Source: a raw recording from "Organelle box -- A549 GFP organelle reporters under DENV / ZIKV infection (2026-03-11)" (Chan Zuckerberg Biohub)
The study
Live A549 human lung adenocarcinoma cells, each well carrying one GFP-tagged organelle marker, were imaged in 3D every 6 h on a spinning-disk confocal, in two uninfected wells, a Dengue-virus well and a Zika-virus well. With this marker there are 9 Dengue, 9 Zika and 18 uninfected fields.

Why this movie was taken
It is one field of the Zika well (D1), part of a collection for comparing organelle reporters with and without virus; nobody chose it for what it shows. Left: GFP-tagged MAP1LC3B (a marker for autophagosomes), maximum projection that may not span the whole cell depth, gamma 0.7, fixed contrast; the brightest parts can saturate. Right: label-free phase of the same field, one plane, reconstructed from brightfield. 0.353 µm per pixel. Only 4 frames, at 0, 6, 12 and 18 h after the first; filming began a few hours after virus was added, exact delay and dose not given. No channel shows which cells are infected. Cells can move, divide or detach unseen between frames. No correction for bleaching, drift or focus was added. Fields of one well may overlap and are not independent replicates.

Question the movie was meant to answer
In a well given Zika virus, do the amount and distribution of the MAP1LC3B signal, and the shape and number of the cells, change over 18 h, and if so how, compared with uninfected wells?

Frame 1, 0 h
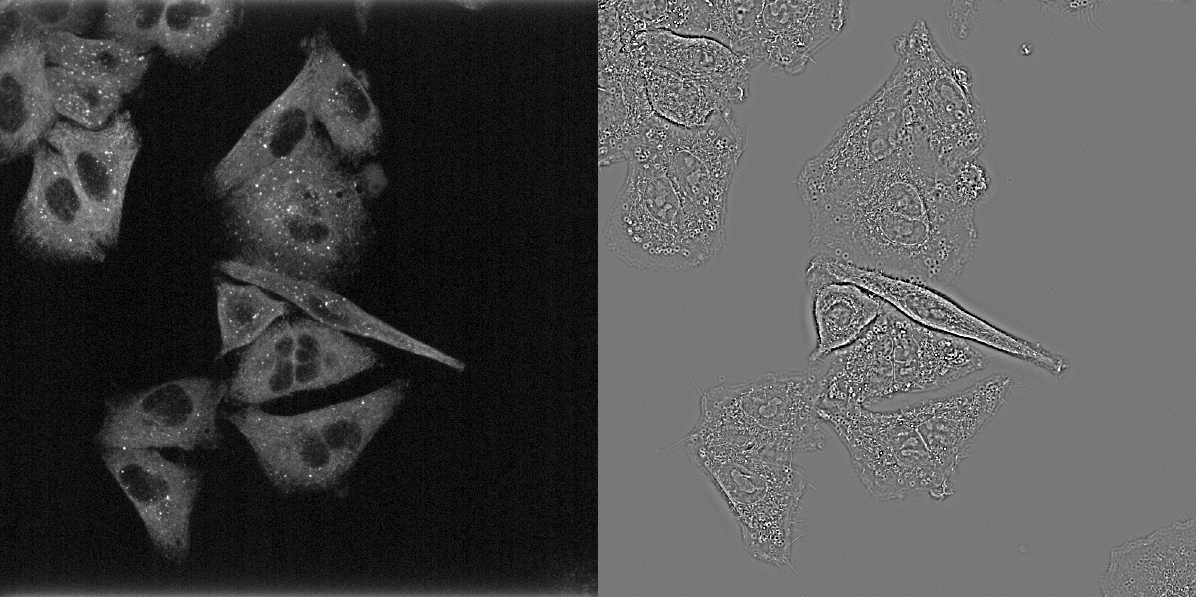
These A549 lung epithelial cells carry GFP-tagged LC3B, which normally sits soluble in the cytosol until the autophagy machinery couples it to lipid on forming autophagosomes. There it concentrates into puncta, which fade once the vesicles fuse with lysosomes and the GFP is quenched or degraded. Puncta number therefore reflects formation minus clearance, not flux. Zika virus replicates on remodelled ER, and in other cells its NS4A and NS4B proteins stimulate autophagy by dampening Akt-mTOR signalling, while its protease cleaves the ER-phagy receptor FAM134B. The experiment asks whether such interference alters LC3B or cell survival here.

For now autophagy looks modest: most LC3B is diffuse in the cytoplasm, with nuclei darker, and scattered small puncta vary between neighbours. They are numerous in the large, spread cell of the central island and sparse in the cell with several nuclear lobes below it, which may be multinucleate or two closely apposed cells. Nearly all cells are flat and attached in loose islands, one is spindle-shaped, and a small granular, rounded body beside the upper island may be a dying cell or fragment. A spread cell at the field's edge shows almost no GFP, so reporter expression probably varies. Virus was added hours ago, so this is not a pre-infection baseline, and nothing identifies infected cells.

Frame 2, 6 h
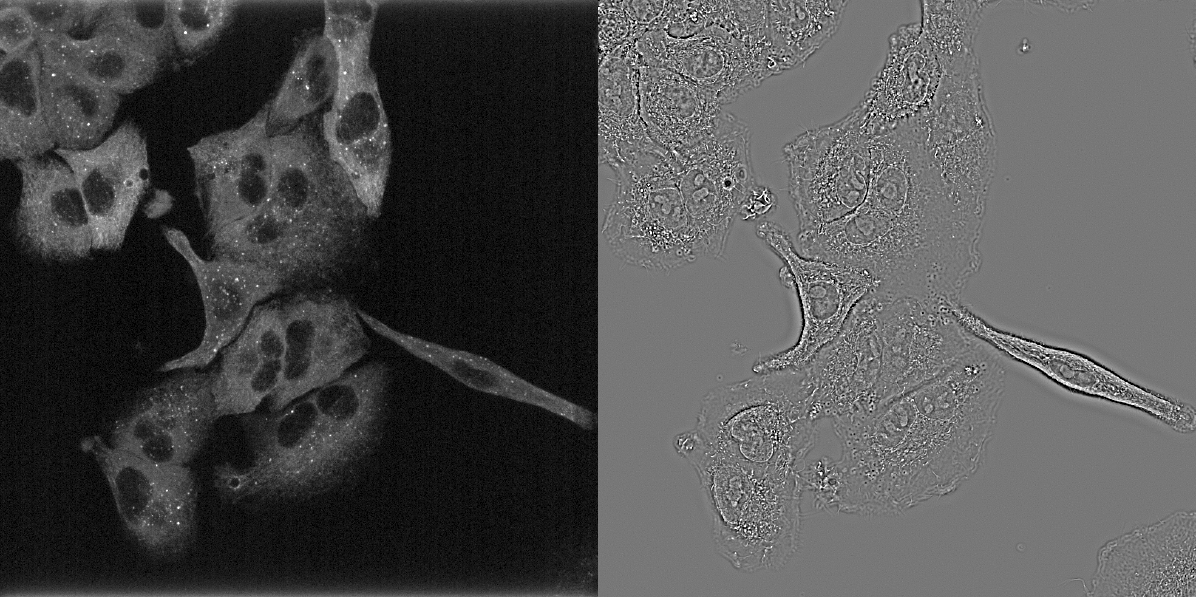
Over these six hours the cells mainly moved and spread, covering about a fifth more of the field, with no field-wide rise in LC3 puncta. The spindle cell migrated outward and now touches the island only at its trailing end, while its former neighbour stretched into a concave-edged shape with two long protrusions. The cell below spread out, narrowing the gap beside it. At least one elongated, more strongly LC3-labelled cell has joined the upper island from beyond the field. None of the cells followed clearly died, and small granular bodies still lie beside the islands, though I cannot link them to earlier ones.

LC3B remains mostly diffuse, and its puncta have shifted cell by cell: they are clearly fewer in the central spread cell and perhaps slightly more numerous at the lower left. Formation, clearance or focus could explain either. LC3B now rings two bodies 3–4 µm across: one dense in phase, beside a dark vacuole in the left island, and one at the bottom cell's edge beside granular material. These are perhaps LC3 on endosomes or engulfed debris, not specific evidence of Zika. The grouped nuclear lobes persist on either side of a seam of cytoplasm that now ends in a notch, which favours two closely apposed cells.

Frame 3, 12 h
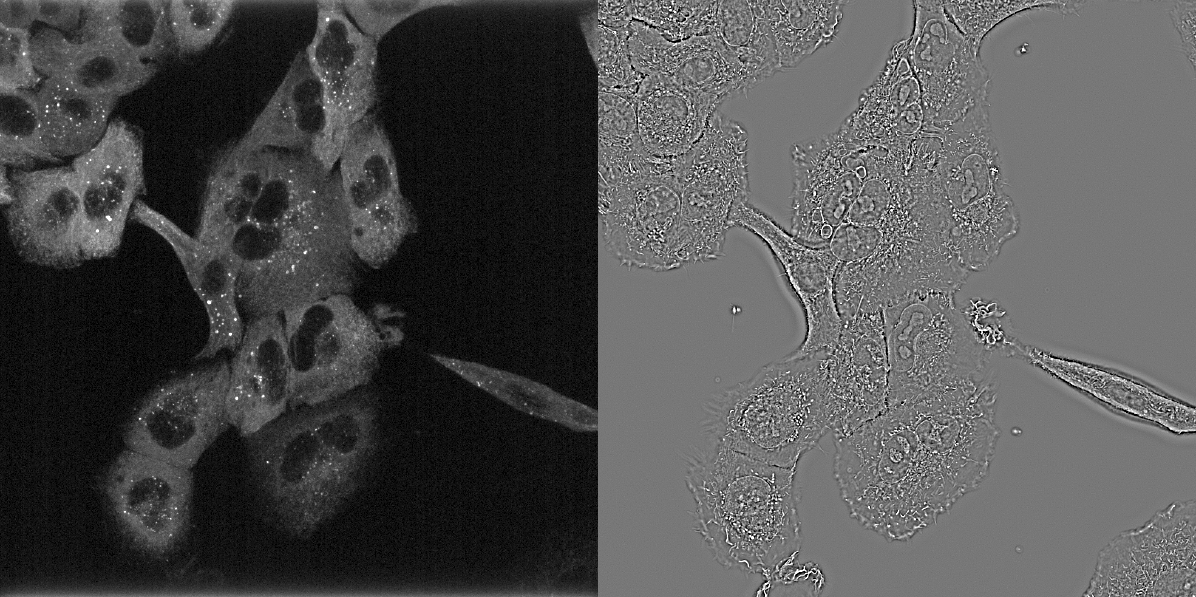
LC3B has now gathered into larger, brighter puncta in several cells, the first change shared beyond single neighbours; bright puncta per cell area are roughly twice those at 6 h. The concave-edged cell, the left-island cell beside it and the small cell below carry the brightest, the last as a cluster next to its nucleus. Puncta have also returned beside the nuclei of the central spread cell, while the broad cell at the bottom of the island stays mostly diffuse. Diffuse LC3B is unchanged overall, so a general brightness gain is unlikely, though focus could contribute. Either more autophagosomes are forming or fewer are being cleared by lysosomes. Zika could do this, but so could nutrient depletion or imaging stress.

The cells remain attached and motile. The spindle cell has pulled away from the island, with granular, weakly GFP-positive material at its tail, perhaps debris or shed membrane. The concave cell now reaches the left island, and neither LC3-ringed body is visible. A clear boundary now divides the grouped nuclear lobes, so these are two apposed cells. The nucleus of the right-hand one curves around a granular, LC3-poor zone. In other cells flaviviruses concentrate ER into such perinuclear replication compartments (PMC10754076), but a normal organelle cluster beside an indented nucleus would look similar.

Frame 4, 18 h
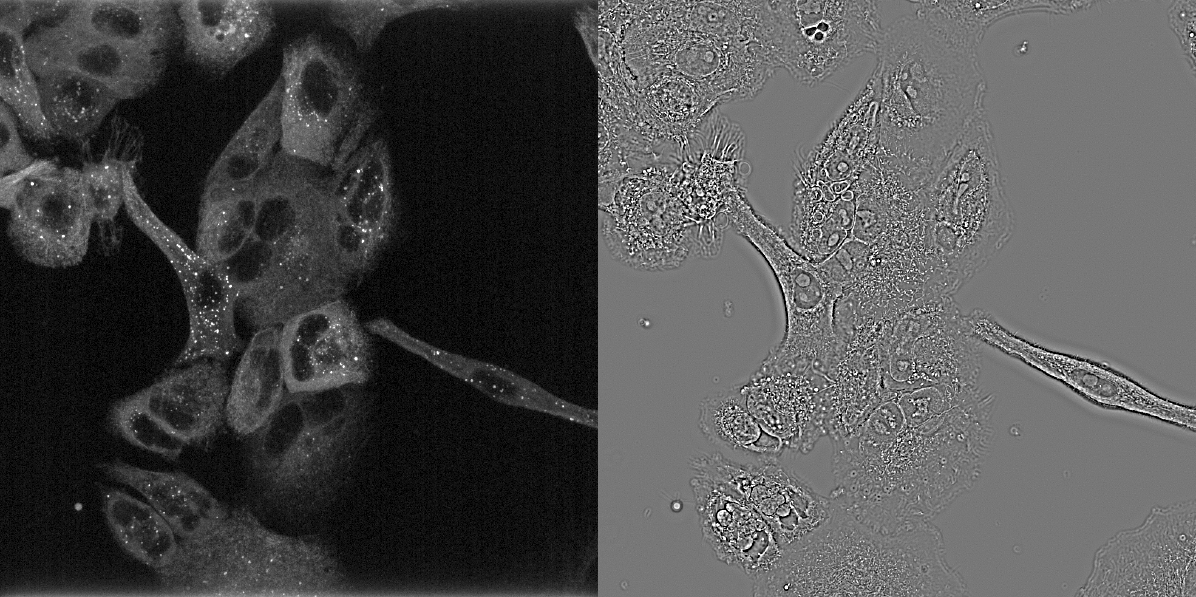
LC3B puncta have increased again, but in selected cells. The concave-edged cell is now full of them from its protrusion to its base, with about 30 bright ones against 12 at 12 h, and they have multiplied in the hollow of the curved nucleus of the cell below. The central spread cell keeps fewer, and the cluster in its small neighbour is gone. Diffuse LC3B has meanwhile fallen in most cells, so a brightness gain is not the cause. Autophagosome formation or clearance probably differs from cell to cell; patchy infection could do that, but so could stress or cell-cycle state, and focus may exaggerate it.

The left-island cell has shrunk, leaving LC3B-containing retraction fibres where it had adhered. At the lower left, the cells have drawn in, a gap has opened, and there seem to be more of them, from unseen division or arrivals. Large phase-clear vacuoles, several micrometres across, now lie beside their nuclei, and small phase-ringed bodies have multiplied in the upper island's left flank. In other work Zika-infected cells fill with ER-derived vacuoles (PMC6971992), so this is compatible with infection but does not prove it. In the upper left island, LC3B crowds around three dense bodies, perhaps engulfed material. A spread cell has entered below, and I see no clear lysis or mass detachment.

The boundary between the two apposed cells persists; the right-hand one has a single lobed or curved nucleus.

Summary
LC3B is mostly soluble in the cytosol, and autophagy couples it to lipid on forming autophagosomes, where it becomes puncta. Lysosomal fusion removes them, so puncta number reflects formation minus clearance. In other cells, Zika NS4A and NS4B stimulate autophagy (PMC8538649) and the viral protease cleaves FAM134B (PMC7670425), so infection could shift either side.

At 0 h, LC3B was mainly diffuse, with small puncta varying between neighbours. By 6 h, the cells had moved and spread, and at least one had arrived, without a shared rise in puncta. At 12 h, larger, brighter puncta appeared in several cells. At 18 h, they filled the concave-edged cell and crowded beside the curved nucleus of another, while the central and bottom cells were mostly diffuse. The response is cell-selective and not simply progressive: the small cell's 12 h cluster was gone by 18 h, and the central cell's puncta fell, returned and fell again. By 18 h, large vacuoles lay in the drawn-in lower-left cells. Most cells stayed attached and motile; the left-island cell retracted, and the spindle cell, separated at 12 h, again lay close to the island at 18 h.

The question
This movie answers partly. Bright LC3B puncta went from about 2.7 per 1000 µm² of cell at 0 h to 2.3, 4.5 and 5.7 at 6, 12 and 18 h, without a rise in diffuse signal, which fell at 18 h; focus could contribute. In three uninfected fields compared with it, the same measure stayed between about 2.7 and 7.1 and fell or changed little by 18 h. The Zika field therefore ends within the uninfected range, though it moves differently. Of two other Zika fields, one also rose and one did not, so LC3B gives no consistent Zika effect.

Shapes changed through spreading, elongation and retraction. Visible cells rose modestly, but division cannot be separated from arrivals, and I saw no mass loss or clear lysis. Cell-covered area grew about 28% here, mostly by 6 h, and 13–26% in the other two Zika fields, against 57–61% in the uninfected ones. The most crowded Zika field had little room left. This suggests slower expansion, but one Zika well and a few fields that may overlap cannot establish it. Infected cells are unmarked and 0 h is already after virus addition, so nutrient depletion, imaging stress and well differences remain possible.

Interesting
First, LC3B puncta rose strongly in some cells but not their neighbours: bright ones in the concave-edged cell went from 2 to about 30, while the central cell ended with fewer than it began. This difference is clear; its cause is not, and uninfected cells also differ from one another. Staining the same cells for Zika envelope protein, and comparing puncta with and without bafilomycin, would separate patchy infection from cell-cycle state or unequal lysosomal clearance.

Second, a small LC3B ring marks the bottom cell's edge beside granular material at 6 h and is gone by 12 h. It stands out more from its surroundings than the left-island ring at the same time, which encloses a phase-dense body. Either could be LC3 on engulfed debris or a swollen endosome. My confidence is low from one time point; minute-scale imaging with a lysosome dye and ATG16L1 mutants lacking LC3-to-single-membrane conjugation (PMC5813257) would test it.

Third, some cells gain granular, LC3-poor zones beside the nucleus at 12 h, and large phase-clear vacuoles appear at the lower left by 18 h. I saw no comparable large vacuoles in the three uninfected fields at 18 h, but one other Zika field had some. Perinuclear flavivirus replication compartments (PMC10754076) and Zika-induced ER vacuoles (PMC6971992) could look like this. I am fairly sure of the vacuoles, not their origin; staining for double-stranded RNA and an ER marker would decide. Lobed and paired nuclei are not a sign of Zika, since uninfected cells have them too, and the central cell already had two nuclei at 0 h.

